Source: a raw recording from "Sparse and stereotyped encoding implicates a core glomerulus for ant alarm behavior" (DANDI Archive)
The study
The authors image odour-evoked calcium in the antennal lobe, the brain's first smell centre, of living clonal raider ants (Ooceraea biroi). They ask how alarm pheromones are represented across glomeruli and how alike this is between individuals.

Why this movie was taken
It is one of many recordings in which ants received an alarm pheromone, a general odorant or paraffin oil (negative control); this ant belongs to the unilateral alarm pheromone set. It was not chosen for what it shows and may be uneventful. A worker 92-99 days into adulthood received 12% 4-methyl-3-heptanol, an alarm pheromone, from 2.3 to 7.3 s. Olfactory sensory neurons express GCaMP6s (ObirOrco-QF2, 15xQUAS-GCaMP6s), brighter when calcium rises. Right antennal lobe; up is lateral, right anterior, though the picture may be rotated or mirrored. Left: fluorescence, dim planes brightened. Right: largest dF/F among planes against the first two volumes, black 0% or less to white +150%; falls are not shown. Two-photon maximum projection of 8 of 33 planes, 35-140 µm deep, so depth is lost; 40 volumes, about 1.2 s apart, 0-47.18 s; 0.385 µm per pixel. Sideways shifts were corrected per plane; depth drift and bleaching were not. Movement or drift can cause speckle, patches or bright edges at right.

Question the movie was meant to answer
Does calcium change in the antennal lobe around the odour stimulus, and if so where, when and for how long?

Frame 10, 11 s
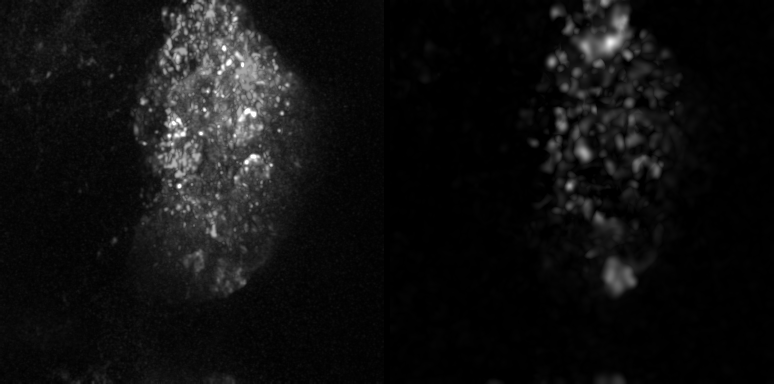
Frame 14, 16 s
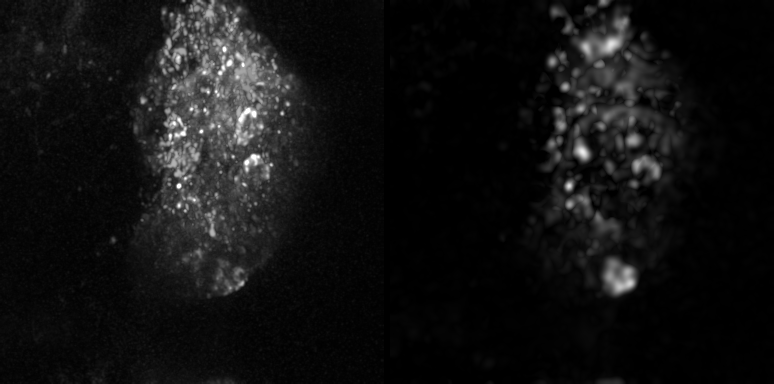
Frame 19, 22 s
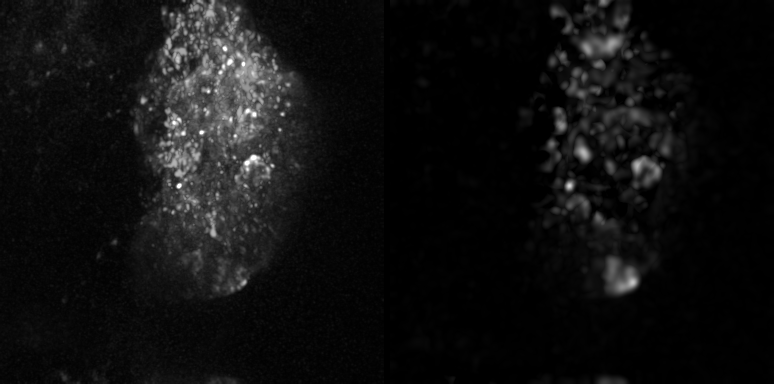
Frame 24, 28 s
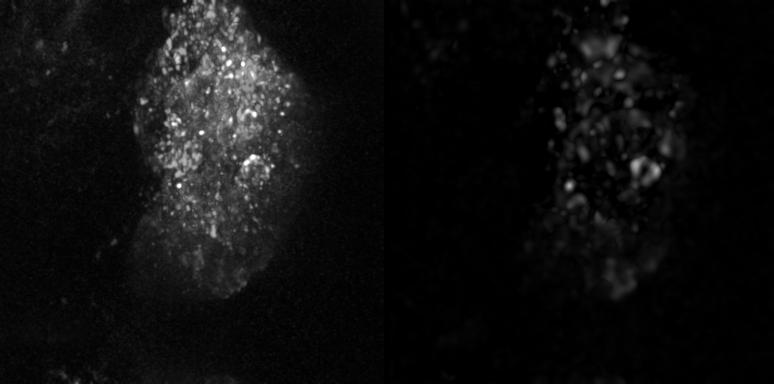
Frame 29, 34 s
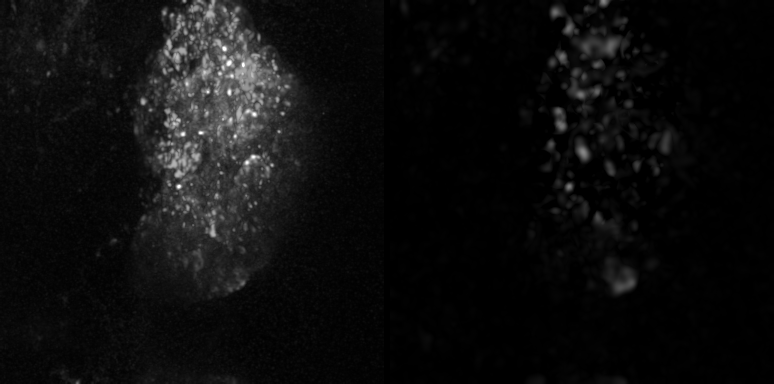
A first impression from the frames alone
One medial glomerulus shows a late-starting calcium rise that far outlasts the pheromone pulse. Frames: the patch is near baseline at 7 s, clear at 8 s and strongest at 12 s, about 5 s after the nominal odour end. Signal recurs in the same place until 47 s. The speckle falls at 8 s while the patch appears, and the patch is bright again at 39-40 s after the rest of the map has collapsed, so whole-lobe drift is a poor explanation. Inference: sticky or slowly cleared pheromone, slow receptor recruitment or persistent firing of the receptor neurons. An off response or spontaneous firing remains possible.

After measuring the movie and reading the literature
Inner-tip patch brightens in both alarm-odour trials
In one ant, a small patch of smell-nerve endings at the inner tip of the smell centre brightened around the end of a 5-second alarm-pheromone puff and faded over about 15 seconds or more, in both of the two trials opened, but not clearly in two other ants, and its timing looks ordinary for this set-up.

Missing tests first: I could not register the raw planes in depth, check that the oil trial holds the same glomerulus, or know when odour left the antenna. In the two other pheromone ants opened, the patch was not found (0 of 2).

Alarm pheromone excites receptor neurons whose endings form glomeruli. Most of this movie's dF/F panel is speckle, with paired gains and losses in the upper lobe. At the medial tip, however, a compact patch brightens as a whole in raw fluorescence. It is faintly up at 6 s, clear at 8.5 s, peaks at 12.1 s and halves by 25.4 s, with a mean of +151% at 8.5-20 s against +0.8 +/- 9% for 34 control discs. The ant's second pheromone trial does the same at the same spot (+102%; half-decay 23.0 s), so the count is 2 of 2 trials in one ant. In an unbiased scan the tip is the strongest medial site in both, whereas in oil every disc falls.

Focus is the serious rival. The movie is a maximum of eight planes 15 um apart, so a depth shift could brighten a glomerulus. When baseline and odour frames with similar lobe structure are paired (r>0.8), the tip is brighter in 14 of 14 pairs in each trial, though pairs share frames. Against this, focus components account for 49-60% and 55-80% of the tip's variance; removing six leaves +42 and +21 points. Lobe PC1 also follows the tip (r=0.60). Movement therefore probably shapes the trace, and I put a real response at about 80%.

The first reader's timing needs trimming. Signal begins within the nominal pulse, which disfavours an off response, though those frames are poorly focused. It returns near baseline at 41-45 s and averages +13% and +1% after 40 s, so it does not persist unbroken to 47 s. A bottom-edge patch co-varies (r=0.89); calling it the facing lobe is inference.

The delay and fade look ordinary. The laboratory's published method uses frames 1-5 as baseline, 9-14 as peak and 6-40 for area under the curve (PMC11265976). Two 3-hexanone glomeruli in another ant halve as late, at 22-28 s. Slow odour clearance or persistent firing could both cause the fade; neither was tested.

The source paper could not be opened. Its follow-up describes few glomeruli answering this odour and plots 90-day data; Camponotus shows slow returns too. What is left as new is one patch in one ant.

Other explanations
(a) Depth movement, possibly triggered by the odour in both trials, bringing a bright glomerulus into one of the 15-um-spaced planes: about 15%. For: structural correlation falls 0.95 to 0.45 by frame 18 then recovers to about 0.77-0.82; lobe PC1 correlates r=0.60 with the tip; focus components explain 49-80%; the ring neighbour dims as the tip brightens. Against: 14 of 14 matched pairs in each trial, repeat with the lobe displaced about 26 px, weak nearest-neighbour prediction (r=0.30, 0.46).
(b) Off response: about 5%. Against: rise in frames 6-7, though small and at moments of poor focus.
(c) Spontaneous firing: about 3%. Against: 50% level in the same volume (8.5 s) in 2 of 2 trials; but only two trials.
(d) Persistent receptor or OSN firing after odour clearance: about 10%; a sub-case of a real response, untested.
(e) Response to the air switch, not the odour: about 5%; the only oil trial shows none but may be out of plane.

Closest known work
Nearest, opened: PMC11265976. Same: line, method, 5 s odours including 4-methyl-3-heptanol, few responding glomeruli, peak window frames 9-14, AUC to frame 40; PGb's 3-hexanone response declines more slowly in old than young ants. Differs: 3% and 48% odour rather than 12%; persistence to 4-methyl-3-heptanol not stated in the text read. Left as new: only the description of this patch in this ant. PMC2841603 (opened): Camponotus projection neurons, 1 s odours; some maxima after odour end, slow return over several seconds, sometimes a prolonged tonic part. Differs: species, second-order cells, shorter fade. PMC3499765, PMC4994068 and PMC11449909: abstracts only, not opened; OSN kinetics in flies and moths.

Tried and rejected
Bottom patch as a wrap-around or edge artefact: unlikely, as it follows the tip and not the top-edge whitening of the later frames. dF/F display artefact: rise is in the left panel too. Saturation: tip mean under 75 of 255. Bleaching: opposite sign (bulk lobe 79 to 68). Pure focus change: disfavoured, not excluded. Reproducible bursting: residual fluctuations agree at only r=0.22 between trials. Upper-lobe speckle: mostly paired gains and losses, largely movement. Supersustained OSN literature: no openable match.
PROJECTION: the movie is a maximum over 8 of 33 planes, with dim planes boosted up to 5-fold. This can merge two glomeruli at different depths, switch which plane dominates, and make a depth shift look like a rise; it also makes percentages approximate. Averaging over frames did not create it (seen in single frames); the clip covers all 40 volumes, so excerpting did not either.

